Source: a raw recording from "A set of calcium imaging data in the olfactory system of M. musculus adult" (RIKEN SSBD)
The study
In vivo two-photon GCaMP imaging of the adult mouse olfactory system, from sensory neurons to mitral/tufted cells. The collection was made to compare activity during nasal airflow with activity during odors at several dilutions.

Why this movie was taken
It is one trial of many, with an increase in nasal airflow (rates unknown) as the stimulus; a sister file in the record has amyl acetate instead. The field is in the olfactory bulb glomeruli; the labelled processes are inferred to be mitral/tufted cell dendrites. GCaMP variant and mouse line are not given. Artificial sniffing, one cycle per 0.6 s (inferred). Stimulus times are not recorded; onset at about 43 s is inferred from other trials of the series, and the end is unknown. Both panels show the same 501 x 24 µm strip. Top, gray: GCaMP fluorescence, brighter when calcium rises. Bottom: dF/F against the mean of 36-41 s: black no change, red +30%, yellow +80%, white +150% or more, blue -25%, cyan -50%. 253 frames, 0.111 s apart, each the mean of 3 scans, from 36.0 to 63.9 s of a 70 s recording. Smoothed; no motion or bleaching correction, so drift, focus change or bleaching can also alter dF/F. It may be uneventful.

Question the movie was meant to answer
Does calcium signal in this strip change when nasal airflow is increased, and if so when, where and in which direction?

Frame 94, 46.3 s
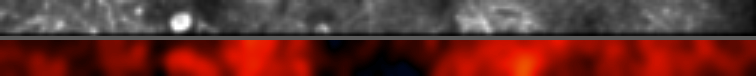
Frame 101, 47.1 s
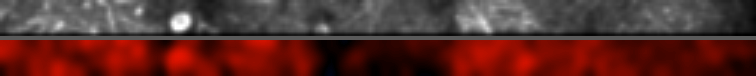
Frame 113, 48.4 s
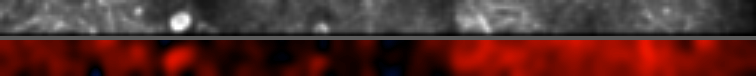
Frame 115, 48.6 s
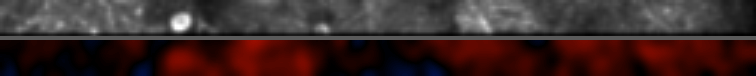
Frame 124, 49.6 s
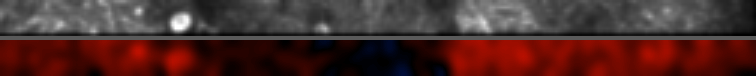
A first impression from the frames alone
A territory without a clear resting rhythm gains an out-of-phase sniff rhythm during airflow and briefly dips below baseline. This neuropil shows no clear 0.6 s rhythm at rest and none after the stimulus. During airflow it pulses about 0.4 s after the far side, and at 50.3 s it is about 5% below its mean while neighbours on both sides are elevated. The opposite sign on a stationary background argues against common movement or brightness change. Inference: higher flow may recruit a late-latency sensory input, or neighbouring glomeruli may inhibit this one on each sniff so that its peak is rebound or release. Mitral/tufted latency diversity is known, but appearance of the rhythm only at raised flow is not explained by the background.

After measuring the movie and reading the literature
Stronger airflow strengthens a late sniff rhythm
In one recording, a patch of the mouse's smell-processing region that barely followed the sniffs pulsed out of step with its neighbours on all 14 sniffs measured while air flowed harder through the nose, and lost the pulse when the response ended.

What is missing comes first. There is one airflow trial, no flow or sniff trace, no presynaptic imaging and no GABA block, so neither repeatability nor cause can be tested. The odor movie of the same strip does not show the late phase in this territory (3 of 14 cycles).

Within the one trial the rhythm is real. The neuropil between the cell body and the small bright spot (Q) pulses at its late phase on 14 of 14 sniffs during airflow, 6 of 10 at rest and 3 of 12 after. Its amplitude is 1.6±0.6%, 5.1±0.6% and 0.3±0.3%. Rest and airflow differ (permutation p=0.0017), and growth exceeds the tuft's by 2.6-fold (95% 1.2-11.7). Tuft and far side lock in all three periods. Three adjoining blocks of 25 hold the late phase, with sharp edges.

Three details need correction. Q is 0.33 s after, or equally 0.27 s before, the far side. Its slower half-rise favours late, though it starts to rise with its neighbours. Absence at rest is not shown: a resting component sits at the airflow phase (p=0.03; p=0.19), and background subtraction makes it 3%. The 50.3 s dip is one frame at -6%, within resting excursions to -9%, and is no evidence for inhibition.

Could processing make this? Averaging 3 scans to 0.111 s leaves 5.4 samples per sniff; it damps the rhythm alike everywhere and cannot give one territory its own phase. Smoothing blurs borders only. Faster signals such as heartbeat could alias, but all territories share the sniff frequency. Gamma makes no difference and Q is unclipped. In-plane sniff-locked motion is 0.09 µm; focus and haemodynamics are unmeasured. The 36-64 s excerpt limits the rest to 7 s, about 10 analysed cycles, which is why the resting verdict stays open. The baseline falls through the trial, so the loss afterwards may partly reflect a lower level than at rest.

The best reading, by inference, is a separate glomerulus with weak, slow airflow drive that follows sniffs more strongly as flow rises. Inhibition by the far side and a hidden resting rhythm remain possible. The nearest opened paper is PMC3027679: in rat, 7 of 12 air-sensitive mitral cells became respiration-locked when deodorized air was turned on. Left as new is a bounded territory with its own phase, once. The likely source, Iwata and others 2017, concerns phase coding under airflow and could not be opened, so it may already show this.

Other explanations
1. The late rhythm exists at rest, hidden by noise or by an in-phase background (about 20%). For: 6 of 10 rest cycles at the late phase; p=0.03 in one test; the dim middle carries a 2% rhythm in tuft phase, and subtracting it gives Q 3.1±0.6% at rest in this movie. Against: 4 of 10 in the odor movie's rest; R p=0.19 and 0.78; little background over the dark vessel in this rest (0.4±0.4%), though 1.9±0.5% there in the odor movie's rest. On this reading airflow doubles rather than creates the rhythm.
2. Neighbours inhibit Q on each sniff and the peak is rebound (about 15%). For: Q nearly opposes the far side. Against: Q rises +80% while neighbours are most active; the dip is ordinary; in the odor movie the tuft rhythm triples to 16% while Q stays at 1.9%. This speaks against tuft-driven, not far-side-driven, inhibition.
3. Motion, focus or haemodynamics (about 5%). In-plane sniff-locked motion is 0.14 px (0.09 µm), alike on both sides. Focus motion and blood signal were not measured.

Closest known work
Nearest opened: PMC3027679 (Courtiol 2011, passages read). Rat mitral/tufted units: 12 of 45 cells air-sensitive, 7 of those 12 went from silent to respiration-synchronized when deodorized nasal air was turned on; flow rate changes spontaneous patterns. Same: a sniff rhythm appears with airflow without odor. Left as new: a spatially bounded territory in mouse, with a phase unlike its neighbours, in one trial.
PMC7378796 (opened, passages): sniff-locking in mouse sensory terminals and projection neurons with diverging phase; cites Iwata 2017 for a phase change with artificial flow frequency. Does not raise flow rate.
PMC6597857 (opened, passages): artificial inhalation; diverse latencies; clean-air responses in 22 of 231 superficial tufted and 0 of 89 mitral cells; clean-air suppression. One flow rate.
PMC8059884 (opened, passages): latency diversity in glutamate input, little evidence for lateral inhibition in suppression. Odor, no flow change.
PMC13116878 (opened, passages): cites airflow responses in about 50% (sensory axons) and 80% (mitral dendrites) of glomeruli.
Iwata 2017: not opened.

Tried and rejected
Common in-plane motion. The 50.3 s dip as inhibition. Display gamma: linear and as-displayed values give the same counts, and no Q pixel is clipped. Background subtraction leaves the airflow result but creates a 3% resting rhythm, so the resting verdict rests on an untested assumption. The injection test is not used: its surrogate noise lacked power at the sniff frequency. Sliding windows hinted at a late resting phase in both movies; per-cycle tests did not support it. My earlier statement that Q's rhythm simply accompanies its activation is withdrawn: the odor movie does not show growth at the late phase.

